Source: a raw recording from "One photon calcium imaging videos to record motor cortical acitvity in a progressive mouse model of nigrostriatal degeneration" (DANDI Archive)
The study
The authors image primary motor cortex (M1) repeatedly in freely moving MitoPark mice, which gradually lose nigrostriatal dopamine neurons, and in controls, during a reach-to-grasp task.

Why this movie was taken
It is one of many recordings collected to follow M1 activity across ages. This is control mouse ncb1788 (non-parkinsonian) at the 14-week age point. Virally delivered CaMKII-GCaMP6f reports calcium in excitatory neurons, listed as layer 5 intratelencephalic cells, viewed from the side through a prism GRIN lens with a head-mounted one-photon microscope at 20 Hz. Left: fluorescence, with out-of-focus glow; any blood vessels look dark. Right: the same field as local dF/F minus its 25 px blur, zeroed at each pixel's 25th percentile in the clip; active neurons appear as bright spots, but vessel edges can show with motion or width changes. Field-wide changes are removed on the right. The clip is an excerpt (raw frames 8737-9933 of 24330), 7 raw frames averaged per frame (about 0.35 s), 0 to 59.45 s on the clip's clock, with no motion or bleaching correction. Contrast is fixed within the clip; orientation may be rotated or mirrored. Scale and reach times are not given. Nobody chose the clip for its content.

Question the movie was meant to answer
Which cells in M1 of a control mouse change in calcium signal during a reach-to-grasp session, when and where?

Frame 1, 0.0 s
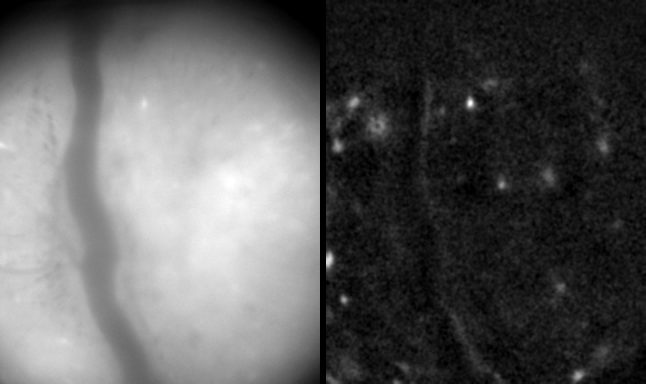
These cells are listed as layer 5 intratelencephalic neurons of a control mouse's motor cortex, the class that projects within the cortex and to the striatum of both hemispheres (PMC8906739), helping to plan and shape forelimb movement. When such a neuron fires, voltage-gated channels admit calcium, which binds GCaMP6f and raises its fluorescence. With viral GCaMP6f in visual cortex, responses fell by half in about 0.35 s, with wide spread between cells (PMC4177405), so each 0.35 s frame reports recent firing rather than single spikes. A large vessel crosses the tissue, dark because haemoglobin absorbs light and blood carries no GCaMP. The recording probes which cells become active during a reach-to-grasp session while nigrostriatal dopamine is intact, as a reference for MitoPark mice.

At the start, activity is sparse: roughly a dozen scattered cells, on both sides of the vessel, stand above their own low level, while most of the tissue stays quiet. One compact cell beyond the vessel is active enough to show through the raw background glow, and another is bright where the field of view cuts off the near-side tissue. A ring-shaped signal on the near side is about twice as wide as the compact cells, so it is more likely an out-of-focus soma or several neighbours than one soma with an indicator-poor nucleus. The faint line along the vessel wall suggests slight motion, not firing. Without reach times, none of this activity can yet be tied to movement.

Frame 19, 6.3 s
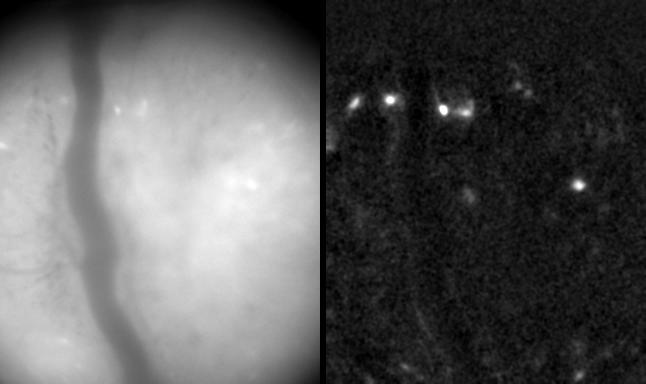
Activity has passed to a different small set of neurons, while most of the field stays quiet. Near the vessel, one cell on each side brightens at about 2 s, fades, then brightens again: the far-side cell is back by 4.5 s, its partner across the vessel only by 6.3 s. Calcium had time to fall between these episodes, so each cell probably fired two separate bursts. The far-side cell steps up a second time just as its partner returns. That overlap may reflect shared input, but two episodes are too few to show coupling. The elongated cell farther out on the near side instead stays active throughout, peaking near 4 s, which suggests sustained or repeated firing over several seconds.

The return at 6.3 s is a joint event. A neuron deeper in the far-side tissue, only weakly active before, switches on strongly between 5.6 and 6.3 s, and a patch beside the recurrent far-side cell, possibly a neighbouring soma or process, rises with it. The ring-shaped signal and several initial cells have faded. The vessel-wall line comes and goes, which still fits slight motion.

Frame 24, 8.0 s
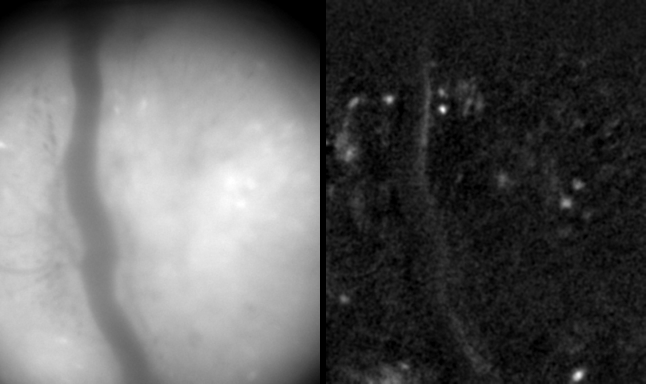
Activity in the far-side tissue is passing from one neuron to its close neighbours. The cell that switched on by 6.3 s fades steadily after 6.6 s, while an adjacent one becomes the brighter of the two by 8.0 s, amid weak, diffuse signal from about 7.3 s. That glow could be out-of-focus cells or dendrites. Adjacent neurons active in turn could share input at different delays, but one sequence cannot show this. Beside the vessel, a second small cell appears next to the recurrent far-side one from 7.3 s.

The cell on the near side of the vessel loses half its signal in about 1 s, and its far-side partner fades at a similar pace. Both are slower than the half-decay of about 0.35 s measured for viral GCaMP6f in visual cortex (PMC4177405), so firing may taper, but slow clearance of a large calcium load would look the same. The far-side cell stays the stronger of the two. A cell near the field's far corner brightens, and a diffuse patch appears near the opposite edge.

The vessel-wall signal moves from one wall to the other around 7 s, and fine texture appears across the tissue at 7.3 s. The vessel moves sideways without changing width, so this is a small brain shift, possibly from the animal moving, and faint new patches are uncertain.

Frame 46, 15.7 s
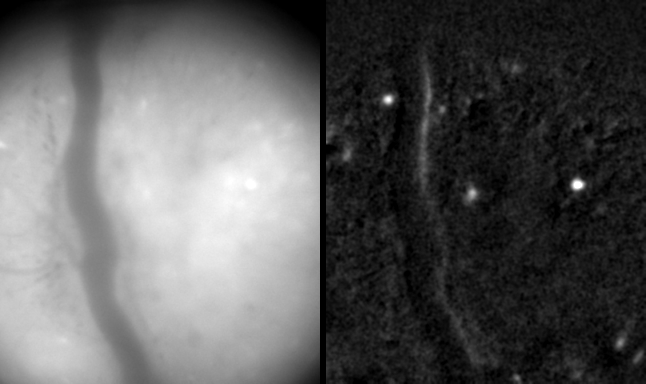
After a lull around 9.4 s, when most cells active at 8.0 s have faded, the population switches on a new sparse combination that includes repeat players. The lull is not complete: the far-corner cell reaches its peak at 9.1 s and declines from there. By 10.5 s a near-side neuron lights directly beside the vessel-side cell that was active earlier, while that cell itself stays weak; it returns at 14.0 s and is strong through 15.7 s. Two near-side neighbours therefore fire at different times. The far-side partner stays weak when the near-side cell returns, which weakens the earlier suggestion of shared input; a neighbour farther from the vessel is bright at 10.5 s.

In the far-side pair, the very cell that lit by 6.3 s becomes the stronger one again. It is elevated without a break from 10.1 to 15.7 s, far longer than one burst's calcium should last, so it probably fires repeatedly. The neighbour rises with it at 10.8 s and then fades, so their earlier sequence was no simple one-way handover. A cell between vessel and pair glows at 10.5 s, fades, then returns.

The vessel-wall line vanishes, then returns by 14.3 s, another small tissue shift. The near-side neuron was bright without it at 10.5 s, so its activity is not just motion.

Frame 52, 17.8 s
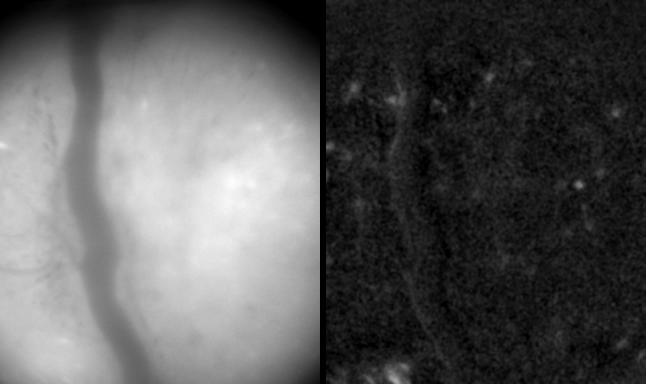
The combination active at 15.7 s winds down, and activity moves to a different part of the field. The cell between vessel and far-side pair fades first, nearly gone by 17.1 s. The strong member of the pair holds through 16.1 s, then declines but remains visible at 17.8 s, and the near-side cell also dims gradually. The pair member takes nearly 2 s to lose half its signal, about twice as long as the cell between, so its firing probably tapers rather than stops. The other declines are no slower than earlier ones and could be calcium clearing after the last burst.

Meanwhile a diffuse patch below the pair peaks near 16.4 s and fades. An elongated signal closer to the pair follows, strongest at 17.5 s, perhaps a process or out-of-focus soma.

Where the field of view cuts off the lower near-side tissue, a tight cluster appears by 17.1 s and grows through 17.8 s, probably several neighbouring neurons recruited together. The vessel-wall signal switches walls around 17.5 s, indicating another tissue shift. The cluster began earlier, so motion alone is unlikely, though it may exaggerate the rise and explain the faint new spots elsewhere.

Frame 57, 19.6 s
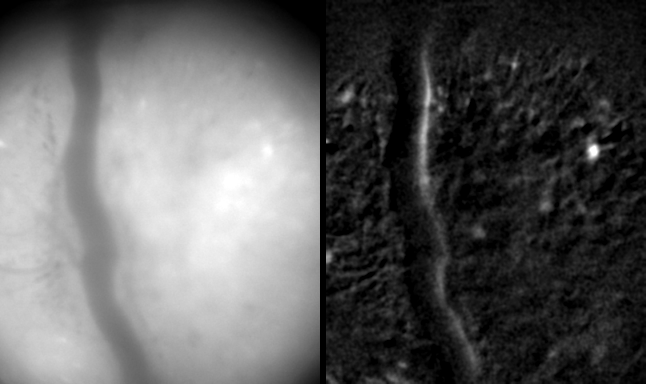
Recruitment spreads rapidly through the far-side tissue, the broadest there so far, but as a staggered sequence rather than one synchronous flash. Two tightly spaced cells beside the vessel light at 18.2 s, one of them the recurrent far-side cell of the first 8 s. Several neurons farther from the vessel join by 18.5 s, while the cluster at the near-side field edge fades by 19.2 s.

Around the far-side pair, activity passes between close neighbours again: the cell strong at 17.8 s dims as an adjacent one takes over, then a third beside them is brightest by 18.9 s. Shared input arriving at different delays could do this, as could local excitation. A deeper far-side neuron, silent until now, rises from 18.5 s to its peak at 19.2 s, bright enough to show through the background glow, so it probably fires a strong burst. A rounder mid-field cell, also new, and one upper near-side cell rise with it.

At 19.6 s the vessel wall and tissue texture mark the largest brain shift yet, though only about an eighth of a cell's width. Recruitment came first, so motion did not create it; movement-related drive is possible, but without reach times that is a guess. Apparent fading at 19.6 s is uncertain, though the deeper neuron clearly stays active.

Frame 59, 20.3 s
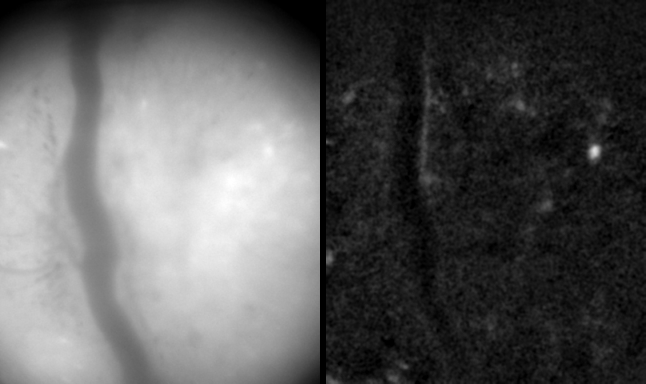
The broad recruitment has ended, leaving the deeper far-side neuron as the only strongly active cell. It stays bright while the tissue is displaced and remains compact and clear at 20.3 s, although dimmer. Its calcium rose within about 0.7 s and has fallen smoothly since 19.2 s, so one strong burst followed by slow clearance would explain it; further weak firing is possible but not needed.

By 20.3 s the brain has moved most of the way back: the texture is gone and only a faint vessel-wall line remains. Most of the population is still quiet, so the fading left uncertain at 19.6 s was largely real. The round mid-field cell disappears by 19.9 s, with the tissue still displaced; a shift of about an eighth of a cell's width cannot carry it out of view, so its calcium fell.

A few neurons stay weakly elevated, including the spots beside the vessel and a dim far-side cell. Another faint group farther from the vessel becomes clear only now, either newly active or previously hidden by motion. Activity falling as the tissue settles could mean that a movement ended, but only reach times could test that.

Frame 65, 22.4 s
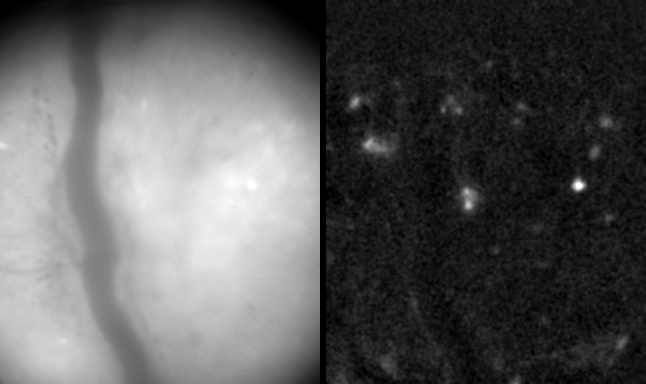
The quiet spell is short: a new group of neurons is recruited on both sides of the vessel within about a second, again in staggered order. Two far-side cells brighten by 20.6 s and a near-side patch by 21.0 s. By 21.3 s the recurrent cell beside the vessel is active again, but with a different partner: a neighbour farther from the vessel lights, while the cell that accompanied it at 18.2 s stays weak. Several cells deeper in the far-side tissue join.

The deeper neuron that outlasted the previous recruitment fades slowly, while another, first faint at 21.0 s, climbs to its brightest at 22.4 s and shows through the raw glow. This is the same far-side neuron that lit at 6.3 s and stayed active from 10 to 17 s, now on its third run. Its rise over more than a second suggests accumulating bursts. A mid-field far-side signal also builds and resolves into two adjoining spots, probably neighbouring somata. On the near side, the first patch shrinks to a compact spot as a second strengthens, while the vessel-side cells weaken after 21.7 s.

The vessel-wall line flickers at 21.3 and 22.0 s, but these cells stay active without it, so brain motion does not explain them. Recruitment returning so soon makes the lull weak evidence that a movement had ended.

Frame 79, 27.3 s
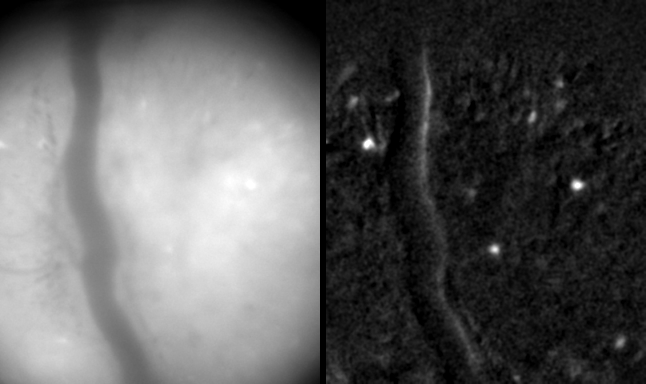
The population narrows to a few persistently active neurons, then partly re-expands. The mid-field far-side pair fades by 24.1 s and one of its spots returns, weaker, from 25.9 s, so it probably fires a second time. The deeper neuron on its third run never falls silent: it dims around 25.2 s and strengthens again from 25.9 s. Five seconds above baseline far outlasts one burst's calcium and implies repeated firing.

On the near side, the lower patch sharpens into two adjoining spots. One stays strong while its partner fades, so they are probably neighbouring somata, or a soma and process, with different activity. The upper near-side cell fades and returns by 26.2 s. Just before it, two neighbouring cells close to the vessel fire: the one active at 6 and 14 s, then a second beside it, each peaking within one frame of the other and fading within about a second.

A far-side cell only faint at 22.4 s switches on at 26.2 s and climbs to its peak at 27.3 s, when it also shows in the raw fluorescence. It rose before the vessel-wall line and tissue texture marked another brain shift at 27.3 s, about half the size of the one at 19.6 s, so motion did not create it. Faint new spots within that texture remain doubtful.

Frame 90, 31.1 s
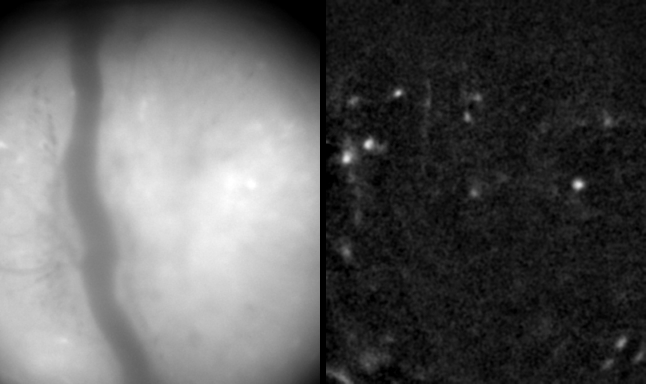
Firing continues in a few persistent neurons, and two upper near-side cells now fire strongly beside them. One is the upper cell that returned before, peaking at 28.7 s and fading by 31.1 s; the other, close to the vessel, lights at 27.6 s, peaks at 28.7 s and stays active through 31.1 s, with a second rise at 29.7 s that suggests repeated bursts. The deeper far-side neuron remains bright throughout, extending its probable run of repeated firing. The far-side cell that had just switched on fades from 27.6 s and is gone by 30.4 s, halving in about 1.2 s, which fits one burst clearing as well as tapering firing. The mid-field far-side signal brightens at 28.0 s, dips, then peaks around 29.4 to 29.7 s, probably from separate bursts.

Lower on the near side, the weaker partner in the adjoining pair strengthens until 28.7 s, then fades while its neighbour stays bright, supporting at least partly separate activity. By 31.1 s that neighbour dims as another cell lights farther from the vessel; the faint streak beside it could be a process. A far-side cell appears at 29.7 s, with a thin line at 30.4 s that may be its dendrite.

The tissue shifts at 29.4 and most at 30.8 s, but these main signals persist between shifts, so motion does not explain them.

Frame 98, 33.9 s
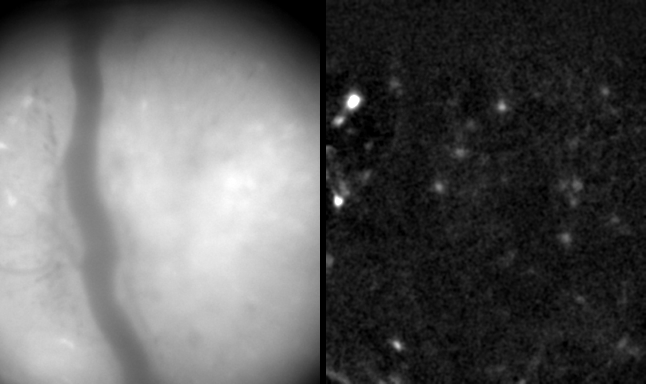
The near-side tissue now holds the strongest firing, while the deeper far-side neuron's long active run winds down. The upper near-side neuron that peaked at 28.7 s and faded by 31.5 s fires again, abruptly, by 32.2 s. It brightens further to a peak at 32.9 s, about twice its earlier height, becomes visible in the raw fluorescence and stays near that level through 33.9 s, so a strong initial burst was probably followed by continued firing. The weaker spot touching it could be a neighbouring soma or a proximal dendrite. A lower near-side cell rises in parallel, dips at 33.6 s and recovers, suggesting renewed bursts.

The previously dominant adjoining near-side spots are fading, but their decline began at about 30.4 s and was more than half complete before the upper neuron switched on. Inhibition driven by that neuron therefore cannot have started it; waning input is simpler. The deeper far-side neuron falls to a weak, diffuse signal, while several far-side cells brighten modestly around 33.6 to 33.9 s. The faint vessel-wall line at 32.2 s soon disappears, yet the near-side signals persist, so motion does not explain them.

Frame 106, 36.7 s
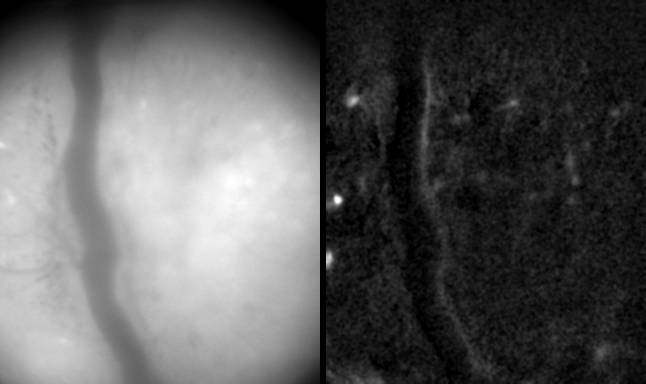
The near-side upper neuron ends its long active run together with much of the group firing around it. It holds about its full level until 34.6 s, then falls by half in about 1.2 s, so renewed firing since 32.2 s stops or tapers there. The cell below it climbs to the highest peak so far at 34.6 s and then also falls, to less than half by 36.7 s, though the display hides this because both cells exceed its range. Adjoining spots toward the vessel brighten until 35.0 s and fade; they could be neighbouring somata or processes. On the far side, a tight group of neurons peaks near 34.6 s and weakens by 35.7 s, and an upper cell peaks at 34.3 s. Peaks within about half a second of each other on both sides of the vessel suggest a shared drive that ends, though one episode cannot prove it.

A third near-side cell, where the field of view ends, builds slowly from faint at 33.9 s to bright by 36.4 s, suggesting accumulating calcium from repeated firing, though drift at the border could contribute. A new far-side spot near the vessel appears by 36.0 s.

The vessel-wall signal at 36.7 s marks another brain shift, about a third the size of that at 19.6 s. Most of the decline came first, so motion did not cause it, but faint streaks at 36.7 s are doubtful.

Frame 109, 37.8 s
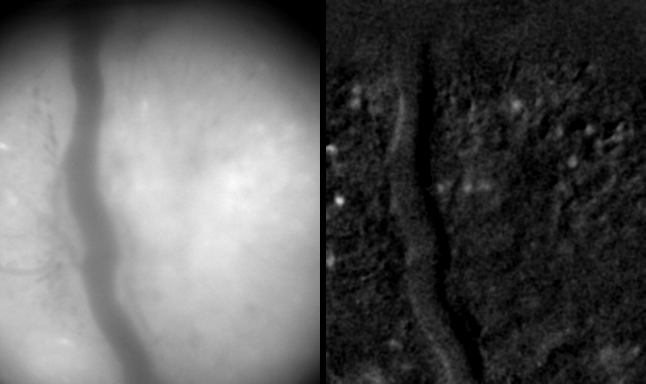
Firing is dying down. The near-side neuron far from the vessel is still the brightest cell, but its calcium has been falling smoothly since its peak at 34.6 s and drops by about another third here, with no new rise, so this is mostly the tail of that event rather than proof of continued bursting. The cell at the field's near-side border dims gradually too. Higher on the near side, the remaining signal resolves by 37.1 s into two adjoining spots beside a diffuse patch, then weakens. These could be neighbouring somata, with dendrites or out-of-focus cells behind the glow.

On the far side, part of the streak I doubted at 36.7 s persists once the tissue has settled at 37.1 s, so it was not purely motion. A compact cell brightens there by 37.4 s, before the next shift, and probably fired.

At 37.8 s, the reversed vessel-wall signal and tissue texture show a large displacement the opposite way, the strongest since 19.9 s. A short row of spots beyond the vessel appears only then, so recruitment is possible but unproven. The new edge spot overlies a structure already bright in the raw fluorescence, making motion a likely explanation.

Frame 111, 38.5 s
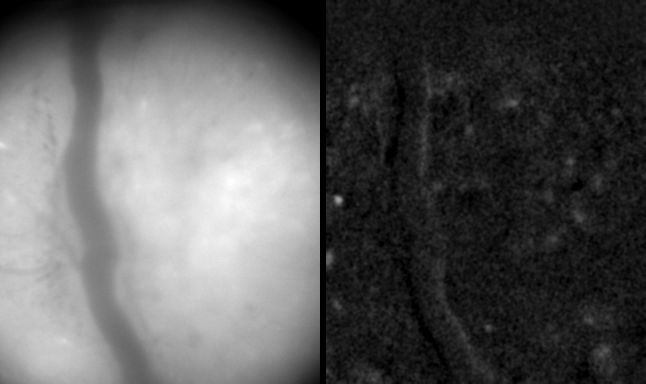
The short row of far-side neurons beyond the vessel really was recruited: at least two of its spots stay distinct at 38.1 s, after the texture of the large displacement has gone, which settles the doubt I raised at 37.8 s. They fade almost to background by 38.5 s, so each neuron probably fired one brief burst and then stopped, unlike the cells with long active runs. Their close timing suggests shared input, but one event cannot establish it.

Firing then falls to one of the lowest levels of the recording so far, with about three cells above background. The compact upper far-side cell persists but dims, while a few fainter cells appear deeper in the far-side tissue at 38.5 s; a smaller shift at that moment leaves these uncertain. The near-side neuron far from the vessel is still visible, but its calcium continues the smooth decline that began after 34.6 s and is now about a fifth of its peak, so it has probably stopped or nearly stopped firing. The edge spot I suspected of being motion weakens as the tissue settles and disappears by 38.5 s although its structure remains in the raw fluorescence, which supports that reading.

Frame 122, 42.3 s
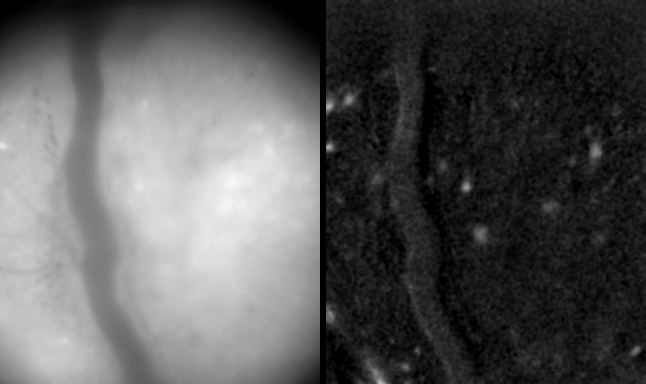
Firing returns in a few far-side neurons that take turns, after the near-side activity has run out. The near-side cell that peaked at 34.6 s completes its slow decline and is almost gone by 41.6 s. The compact upper far-side cell instead strengthens from 39.2 s, peaking near 39.5 s, joined briefly by one nearer the vessel, then both fade.

A mid-field far-side neuron takes over, rising from 40.6 s to a peak at 41.3 s that also shows in the raw fluorescence, then falling by half within a second. This rapid rise and single smooth fall fit one strong burst. The faint streak leading from it could be its apical dendrite. Farther out, one cell bright at 40.6 s fades and a close neighbour is brighter by 42.3 s.

The tissue sits slightly displaced from about 40.6 s and again at 42.0 to 42.3 s. The new round far-side cell, which occupies the place of the one active at 19 s, and the upper near-side pair may be firing, but the streak at the near-side field border, like the edge spot that tracks the shifts, is probably partly motion.

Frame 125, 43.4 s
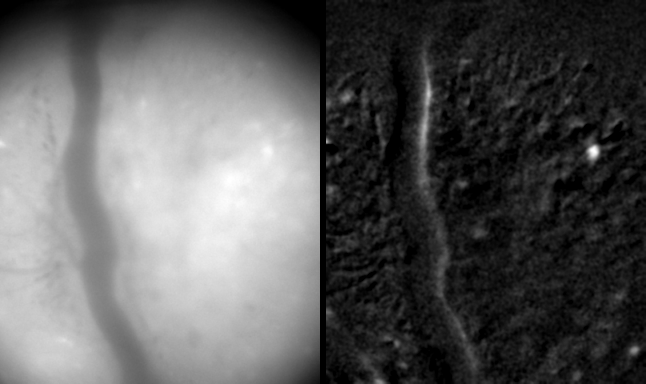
One outer far-side neuron, probably the neighbour that was becoming brighter at 42.3 s, now fires strongly and dominates the field. It is the same deeper neuron that fired at 19 s and has been silent since about 22 s. Its calcium jumps by 42.7 s, peaks at 43.0 s, to the same height as before, and has begun to fall by 43.4 s, when the soma still stands out in the raw fluorescence. A rise within about 0.7 s and an immediate fall suggest one strong burst.

The round mid-field cell I was unsure of stays distinct at 43.0 s, when the tissue has almost settled, so it really was active. It too was last active at 19 s, alongside the same outer neuron, and one cell of the upper near-side pair also repeats from that event. The compact cell between the round one and the vessel dims gradually, as its calcium clears. The near-side edge spot and border streak fade as displacement falls, consistent with motion.

At 43.4 s the brain shifts strongly the opposite way, in the same direction as at 19.6 s and again about 0.35 s after the outer neuron's peak. The neuron brightened before the shift, so motion did not create its signal. The same cells firing just before the same displacement hints at a repeated movement, but two occurrences and no reach times leave this a guess.

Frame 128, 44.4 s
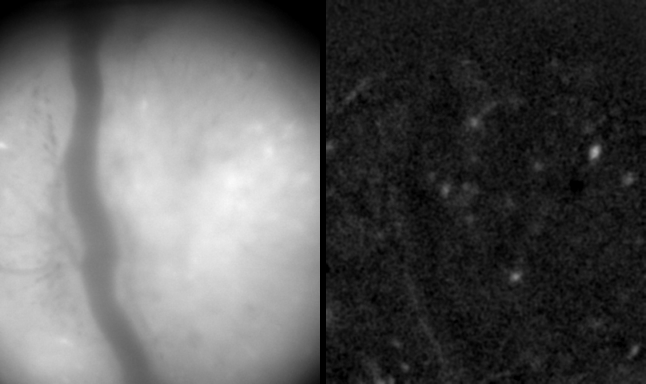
Firing passes from one dominant neuron to a sparse, weaker far-side group. The outer neuron's calcium has fallen smoothly since 43.0 s, by half in about 1.1 s, yet it is still the brightest cell at 44.4 s. This fits clearance after one burst, as after its first event at 19.2 s.

Meanwhile, a neighbour farther out rises from faint at 43.7 s to clear at 44.1 s. A mid-field neuron and one beside the vessel also appear by 44.1 s. All three persist at 44.4 s, when the large displacement has almost gone, so motion does not explain them. Faint spots around the vessel-side cell may be neighbouring somata. An upper far-side cell becomes visible only at 44.4 s, with a short streak that could be its dendrite; motion may have hidden its onset.

The brain peaks in displacement at 43.7 s and settles by 44.4 s, closely retracing the size, direction and timing of the excursion at 19.6 to 20.3 s. This strengthens the idea that the animal repeated one movement, though its nature is unknown. The round cell is lost by 43.7 s and does not return as the tissue settles, so its calcium fell.

The cell-sized dark spot lies exactly where the far-side neuron with the long runs fired until about 33 s, so it probably shows that neuron silent against a baseline raised by its own frequent activity.

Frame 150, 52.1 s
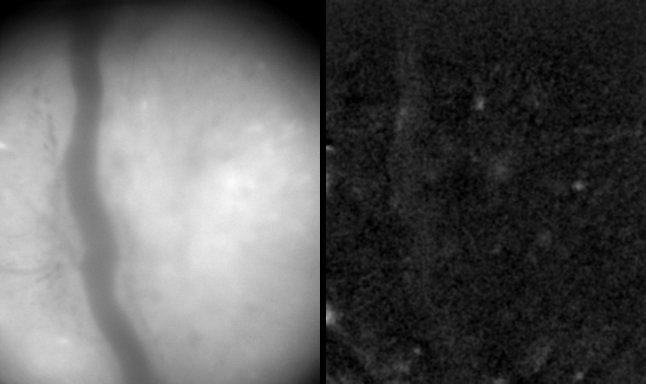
Firing stays sparse and turns over among far-side neurons, but several cells are repeat players. As the outer neuron fades to nothing by about 47 s, the upper far-side cell strengthens to a peak at 46.5 s and weakens again, probably one run of repeated bursts. A different neuron close to it is bright at 50.7 s and weak by 52.1 s, so activity again appears in adjacent cells at different times.

The dark spot at 44.4 s is confirmed as a silent neuron: the far-side cell of the long runs lights at exactly that place at 46.2 s, is lost by 48.3 s, and is active again from 49.7 to 52.1 s, though at about half its earlier height. A cell that fires often has a raised baseline, so its silence appeared as a hole. The mid-field cell that fired at 27 s likewise returns at 46.5 s and again at 50.0 to 50.7 s, when a neighbour joins it. The far-corner cell of the opening seconds fires from 47.9 to 50.0 s, with an upper cell near that side of the field; by 52.1 s most of this activity has subsided.

The vessel wall marks shifts at 45.8, 46.9 and 49.7 s and a reversed one around 51.4 s, but the main cells keep their places or stay active once it weakens, so motion does not explain them.

